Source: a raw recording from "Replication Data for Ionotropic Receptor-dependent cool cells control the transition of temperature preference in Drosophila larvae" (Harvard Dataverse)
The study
The authors ask how Drosophila larvae of different ages sense temperature and choose where to stay, and examine the dorsal organ cool cells (DOCCs), three sensory neurons on each side of the head, each with a "dendrite bulb".

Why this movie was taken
It is one of 21 recordings made to follow DOCC calcium during temperature cycles in larvae 72 or 120 h after egg laying. This larva is 120 h old (late third instar), alive and held in PBS between slide and coverslip. Ir21a-Gal4 drives the calcium sensor GCaMP6m in DOCCs (grey, brighter when calcium rises); not all need be in view. Other grey signal is probably autofluorescence. Each frame is a maximum projection of a confocal z-stack, so depth is lost; 87 frames, 2.40 s apart, 0 to 206.5 s, 0.298 µm per pixel. Nominal protocol: about 26 °C for 0-30 s, cooling towards 14 °C at 30-60, 90-120 and 150-180 s, each followed by 30 s of rewarming. The actual temperature trace is unknown and may be offset by several seconds. Contrast is fixed within this movie but not comparable with others. There is no motion correction, so movement and focus shifts can also change brightness.

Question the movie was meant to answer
Does fluorescence in the labelled cells change over the temperature cycles at this age and, if so, where, when and how consistently?

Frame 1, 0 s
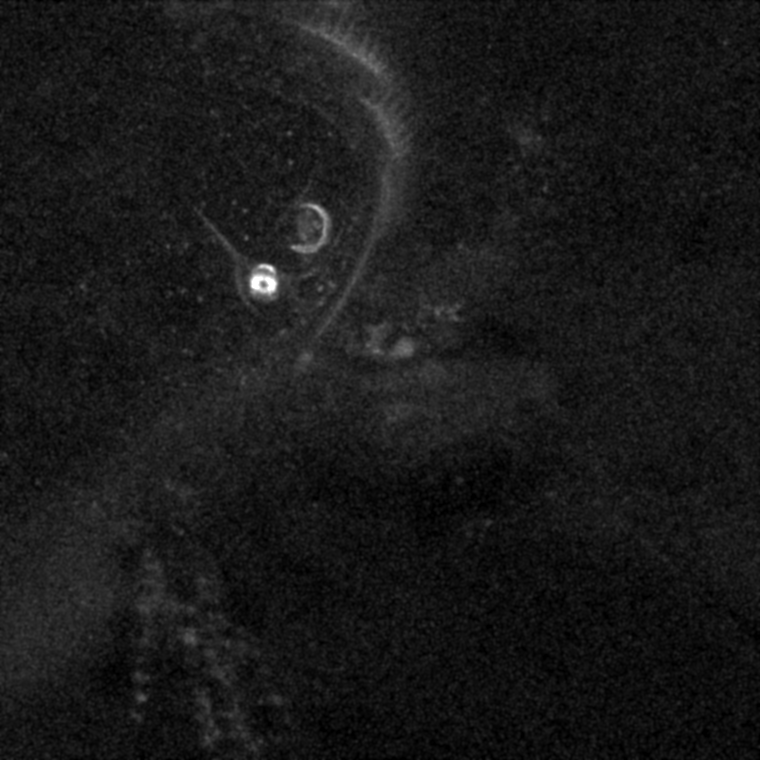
The dorsal organ cool cells are three thermosensory neurons on each side of the larval head. Each has a cell body in the dorsal organ ganglion, an axon to the brain and a dendrite ending in a bulb near the organ's cuticular dome. In other work, Ir21a, acting with Ir25a and Ir93a, makes these neurons respond to cooling: calcium rises as temperature falls and drops on rewarming, a signal larvae use to steer away from cold. Here GCaMP6m reports that calcium through three nominal cooling and rewarming cycles, testing whether the response is present and repeatable late in the third instar.

The larva should now be near 26 °C, before the first cooling, so the cool cells are expected to be at low baseline calcium. No unmistakable neuron with soma and dendrite stands out, consistent with a dim resting sensor, though cells could also lie outside the imaged depth. The brightest object, a small capped ring, and the crescent beside it look more like autofluorescent cuticle of head sense organs than somata, but I cannot exclude labelled dendritic endings within the ring. The faint patches across the curved, probably cuticular fold could be weakly labelled cells or other tissue. One frame gives a starting level, not evidence of activity.

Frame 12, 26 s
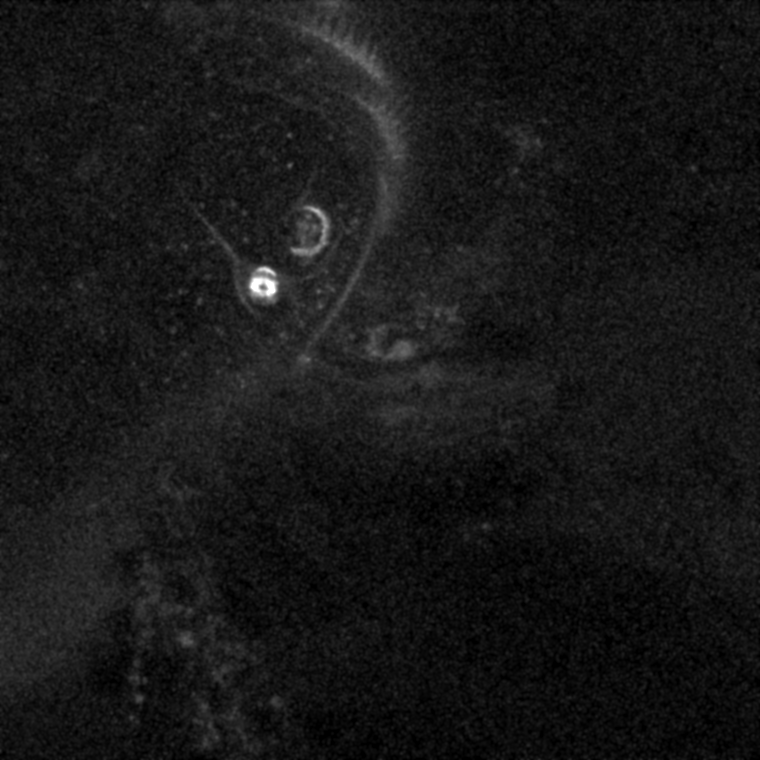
The cool cells give no visible calcium response during this nominally warm period, as expected for cooling-activated neurons held near 26 °C. In other work these cells respond mainly to falling temperature, so with no cooling there should be little Ir21a-dependent current to raise their calcium. The capped ring and crescent keep similar brightness, and no bright soma or dendrite emerges from the background.

The patches across the fold keep their brightness and outline, a compact rounded body beside a hooked profile, and the head drifts by well under a micrometre. Beneath them, two much fainter rounded bodies stay close to their starting level; they could be cool-cell somata with little calcium, or tissue lying outside the imaged depth. This quiet stretch provides a baseline: a convincing cooling response should clearly exceed these small fluctuations, without matching shifts in the cuticle.

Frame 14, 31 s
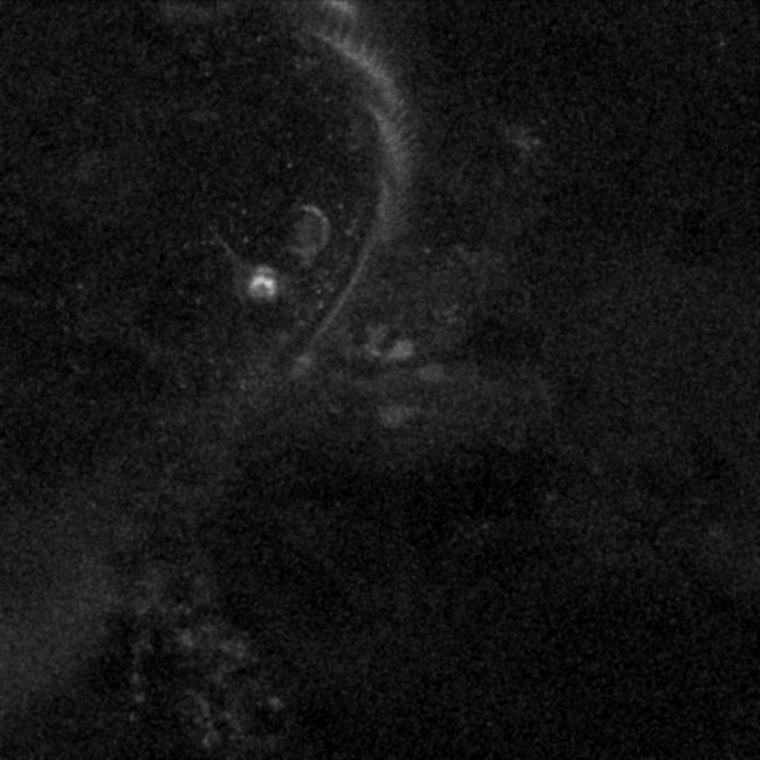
The head has probably moved relative to the imaged depth just as cooling is due to begin, so the sudden dimming here is not good evidence of falling calcium. Between 29 and 31 s the capped ring and the neighbouring crescent fade and blur together, and the fine cuticular lines beside the ring weaken too. A calcium change in cool cells should not dim cuticle, and cooling should raise their calcium rather than lower it. Either a small contraction of the larva or thermal shift of the slide could do this; the frames cannot separate them.

Across the fold, the patches stay visible, and two compact, rounded ones become clearer beneath the earlier pair. They could be cool-cell somata, whose calcium is beginning to rise, but the same shift could simply bring deeper tissue into focus. If they are responding cells, they should brighten further during cooling and fade on rewarming while the cuticle stays steady.

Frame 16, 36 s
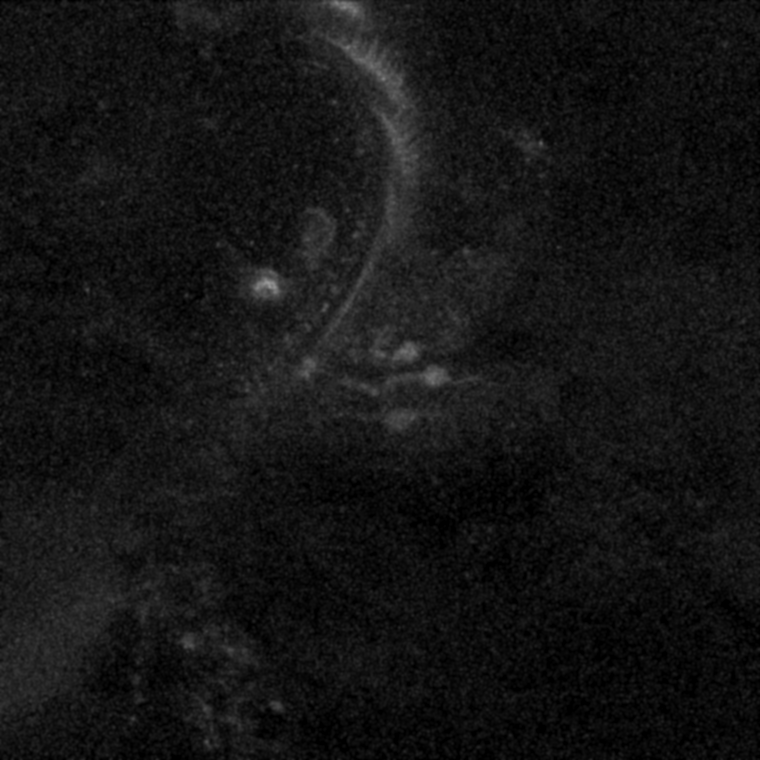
At least one cool cell now probably shows itself, with calcium starting to rise within seconds of nominal cooling onset. The upper of the two rounded bodies across the fold brightens in steps from 31 to 36 s, and thin processes appear on opposite sides of it. This is the bipolar form of a sensory neuron: the process toward the fold is probably the dendrite and the opposite one the axon. That makes it a much better soma candidate than the earlier, irregular patches, which brighten little. The lower rounded body changes only slightly.

Cooling-gated Ir21a current, followed by voltage-gated calcium entry, could raise calcium in soma and processes together. However, the capped ring and crescent keep dimming, so the head is still shifting through focus. That rules out a general brightness gain, but deeper tissue coming into focus could also sharpen the neuron. A fall on rewarming would favour calcium.

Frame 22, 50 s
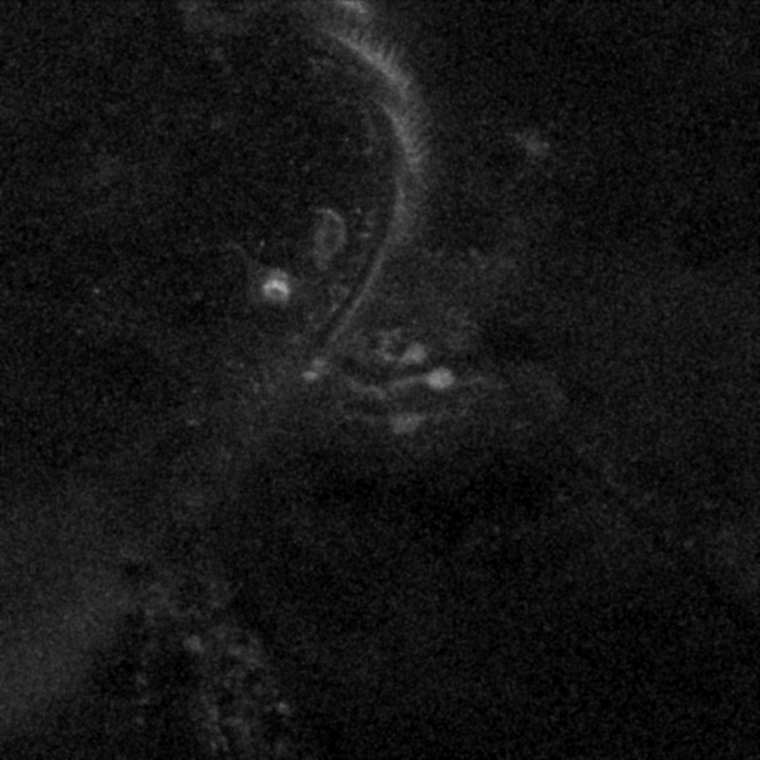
The clearest cool cell goes on loading calcium after 36 s and then probably holds it as nominal cooling continues. Only about half of its rise was complete at 36 s; its soma reaches nearly three times its warm level by about 43-48 s and then levels off, while its process toward the fold becomes easier to follow. The lower rounded body shows a thin process toward the fold too, making it a likely second neuron. The upper pair, already bright before cooling, does not brighten, which argues against a cooling response there.

Both visible processes point toward two small spots at the base of the fold. One of them, barely visible in the warm, roughly doubles from the start of cooling to 50 s, while the other, right beside it, stays level. The rising spot is therefore probably a dendrite bulb, where cooling would be transduced, and the steady one more likely cuticle; I cannot yet trace a dendrite into it. A sustained signal would fit continued Ir21a-dependent drive while temperature falls. The capped ring and crescent sharpen only slightly, so focus may contribute, but it hardly explains one spot rising beside a steady neighbour.

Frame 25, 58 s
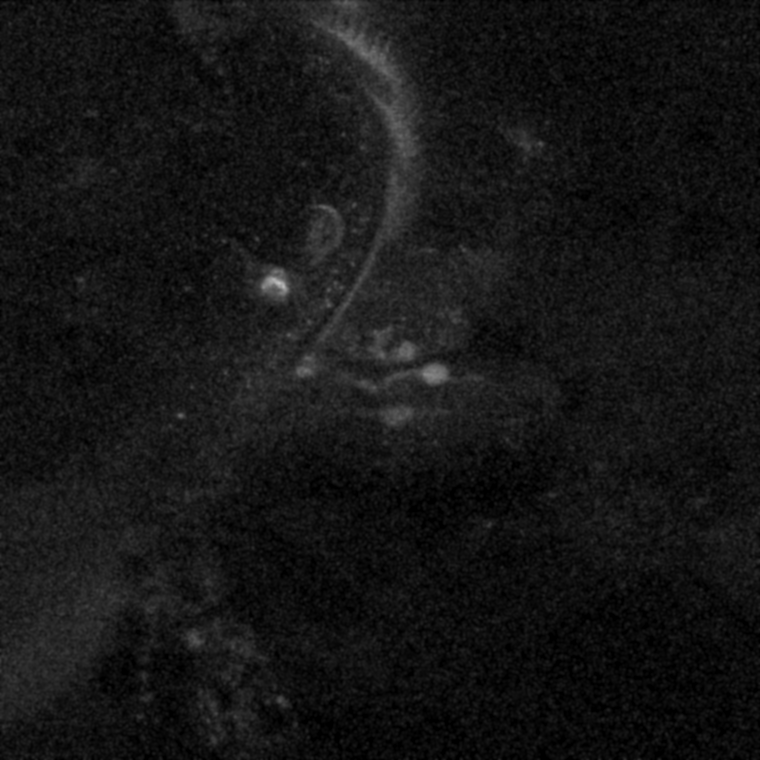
The clearest cool cell probably keeps its calcium raised to the end of the nominal cooling period, without a further rise. Its soma stays about as bright from 50 to 58 s and the process toward the fold remains traceable, while the likely second neuron below also holds its level and the upper pair shows no gain. A plateau could mean that calcium entry through the cooling-gated and voltage-gated channels is now balanced by pumping out, or that the real temperature is falling more slowly; without the trace I cannot choose.

The lower cell shows faint processes on both sides, which strengthens its identity as a bipolar sensory neuron. The likely dendrite bulb dims by about a tenth, but so does the steady spot beside it, and the whole head drifts a little, so this is probably tissue tilting through focus rather than the bulb's calcium falling. No cell has begun a convincing decline.

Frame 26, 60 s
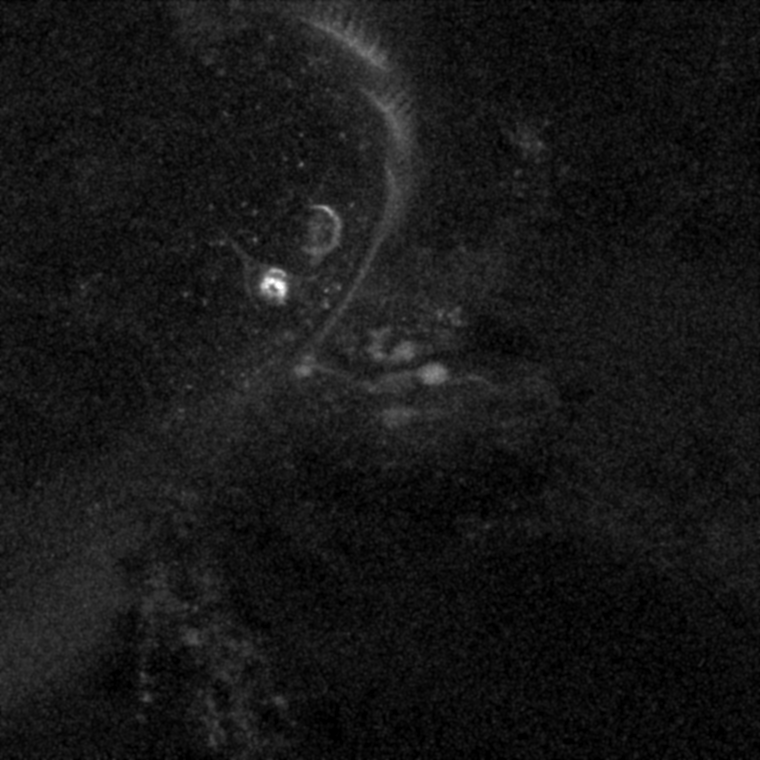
The cool cells probably still hold their calcium as the protocol turns to rewarming, although the head has shifted back through focus and blurs any small change. In a single step from 58 to 60 s, the capped ring brightens strongly, the crescent sharpens and fine cuticular lines reappear, roughly reversing the loss at 31 s. Opposite shifts near both nominal temperature switches make thermal movement of the slide or stage more likely, though a larval contraction remains possible. Focus may therefore follow the temperature cycle and mimic part of a calcium response.

The clearest cool cell's soma keeps its brightness through this step, so it has not begun to lose calcium, while the likely second neuron blurs slightly. A thin process can now be followed almost continuously to the likely dendrite bulb at the base of the fold, which strengthens that identity. A fall once the cuticle settles would be better evidence of calcium decline.

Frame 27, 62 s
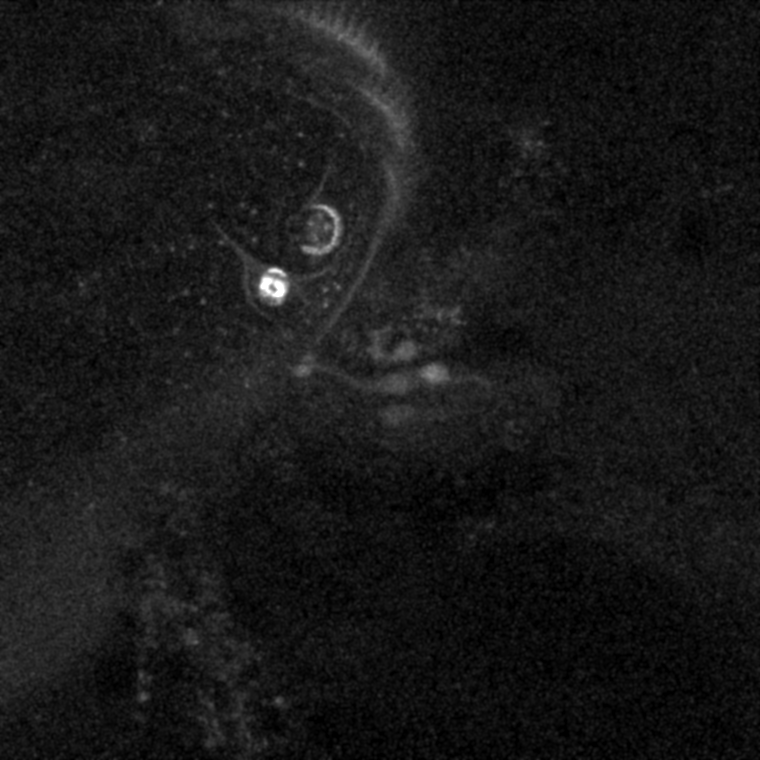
The head is still settling back through focus in the first seconds of nominal rewarming, so cool-cell calcium cannot yet be said to fall. From 60 to 62 s the capped ring brightens again, the crescent closes further around its pale centre, and fine cuticular lines extend beside both. This continues the shift at 60 s, with the imaged depth moving toward the cuticle.

The clearest cool cell looks slightly smaller and dimmer, while its opposite process, the probable axon, remains visible. Falling Ir21a drive could begin this decline, but loss of focus would do the same. The upper pair and candidate dendrite bulbs change little, which argues against a rapid, shared calcium drop. A rounded swelling now stands out on the path between the clearest soma and the bulbs. It could be another cool-cell soma overlapping in projection, so the dendrite I assigned to the clearest cell at 60 s may partly belong to this neighbour.

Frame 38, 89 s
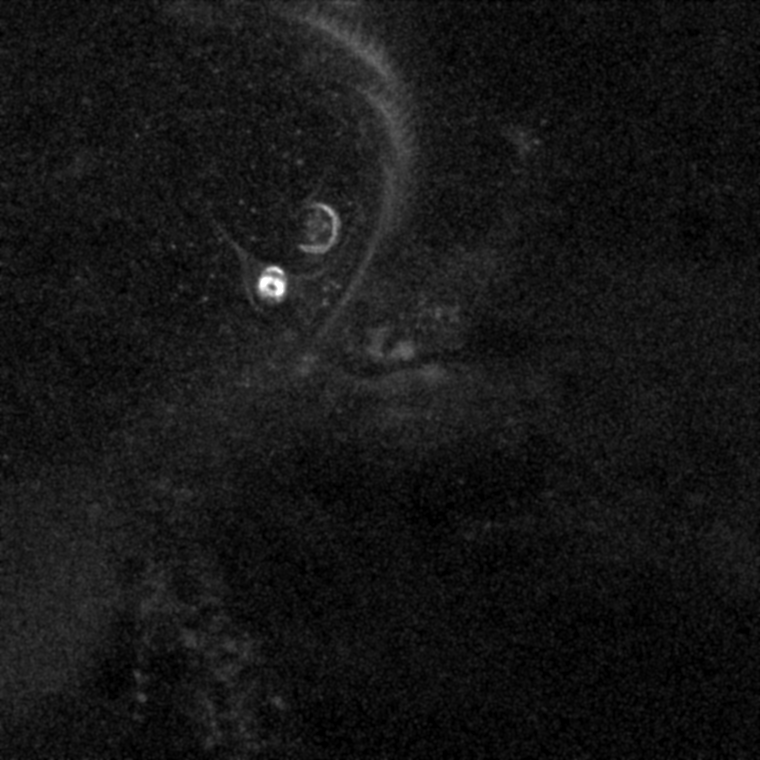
The cool cells are now probably losing the calcium they gained during cooling, the fall expected as rewarming shuts off the Ir21a-dependent drive and pumps clear calcium from the cytoplasm. The clearest soma fades step by step, is about halfway down by 73 s and is close to its warm level by 89 s. The lower cell fades with it. The swelling on the dendrite path stays bright until about 74 s and the likely dendrite bulb fades almost as late; both are halfway down only at about 78-80 s. The steady spot beside the bulb hardly changes.

Through 84 s the capped ring and crescent stay about equally bright and sharp, so the decline no longer follows the cuticle. This is the best evidence so far for a real response. Focus contributes a little by 89 s, when the fine cuticular lines also soften.

The swelling sits at the same dim level in the warm start, when the cuticle was equally sharp, so it is probably a third cool-cell soma at a shallower depth, with its own calcium rise. The upper pair hardly dims and so lacks this response. A second rise during the next cooling would test repeatability.

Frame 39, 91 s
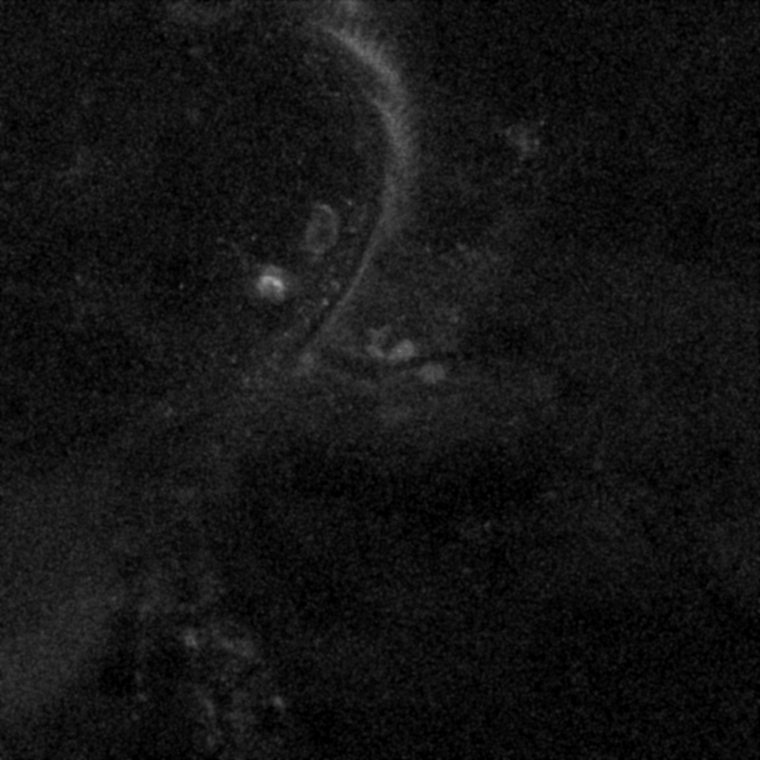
The clearest cool cell has not yet begun a second calcium rise, because its soma only looks more compact as the head jumps back through focus at nominal cooling onset. Between 89 and 91 s the capped ring loses most of its brightness, the crescent collapses into a faint oval, and the fine cuticular lines almost vanish. This repeats the loss at 31 s and opposes the shift at 60 s. Three jumps near nominal temperature switches favour thermal displacement of the slide or stage over chance larval contractions.

Across the fold, the soma stands out as a rounded body where a diffuse band lay before, yet its total signal is unchanged. The swelling on the dendrite path, the likely third soma, drops out at the same step, as a shallower cell should when deeper tissue enters focus, and the likely dendrite bulb dims too. The upper pair keeps its brightness. The clearest soma is thus a better calcium reading across these jumps than the swelling or the bulb. A rise from this new depth, with the upper pair steady, would favour calcium.

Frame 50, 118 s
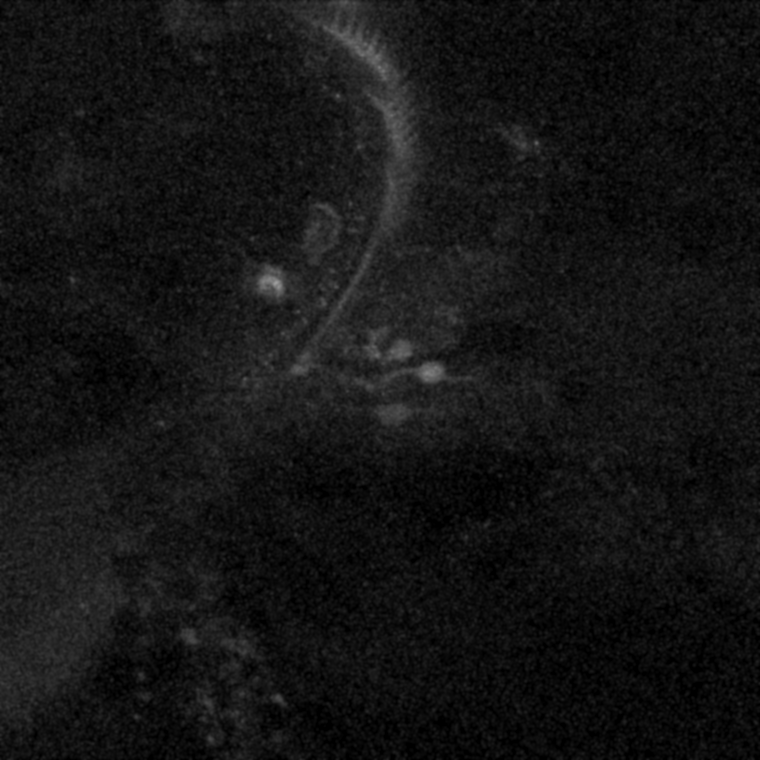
The cool cells probably raise their calcium a second time, as cooling-gated current through Ir21a-containing receptors, and the voltage-gated entry it triggers, again outpace calcium removal. The clearest soma stays flat from 91 to 98 s, then climbs steeply from about 101 s, completes most of its rise by 103 s and stays high to 118 s, while its dendrite toward the fold and its opposite process, the probable axon, emerge. The lower cell rises in the same few seconds, so at least two cells respond together. This start, about 10 s after nominal onset, is later than in the first cooling and the peak is lower; the slide may cool late, or the cells may respond less to a repeat, and without the temperature trace I cannot choose.

The upper pair stays nearly steady, meeting the test set at 91 s. The capped ring fades until about 98 s, then partly recovers while the soma stays bright, so focus does not explain the steep rise. The likely dendrite bulb brightens by about half while the spot beside it stays level, so calcium probably rises there too, but not detectably before the soma. The swelling is not visible, as during the first cooling, when this depth also hid it.

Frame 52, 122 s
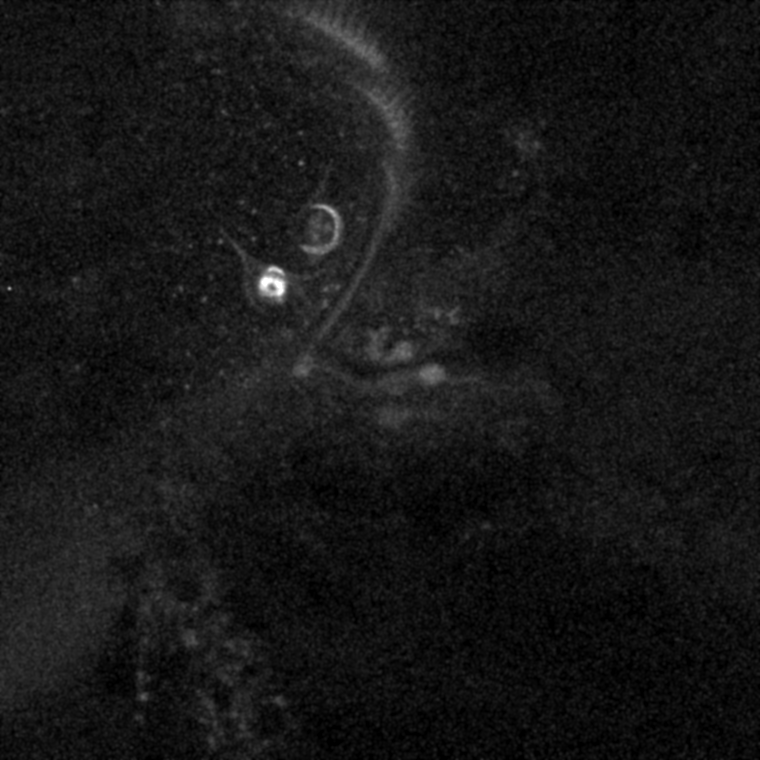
The cool cells probably still hold much of their second calcium rise, because the head shifts through focus just as rewarming should begin and hides any early fall. The capped ring brightens slightly by 120 s and strongly by 122 s, while the crescent sharpens and fine cuticular lines reappear beside both. This matches the shift at 60 s and makes four jumps near the nominal switches, strengthening the case for thermal displacement. Calcium in labelled endings inside the ring should fall on rewarming, so its brightening fits autofluorescent cuticle.

The clearest soma and the lower cell each dim by no more than about a tenth, as either lost focus or falling Ir21a drive would produce. The dendrite path remains visible almost to the likely bulb, which has not dimmed, so calcium has not collapsed along the neuron. The thickening on this path returns with the shift, as at 62 s but fainter, which fits a third, shallower soma carrying raised calcium. Continued fading with steady cuticle would again favour calcium removal.

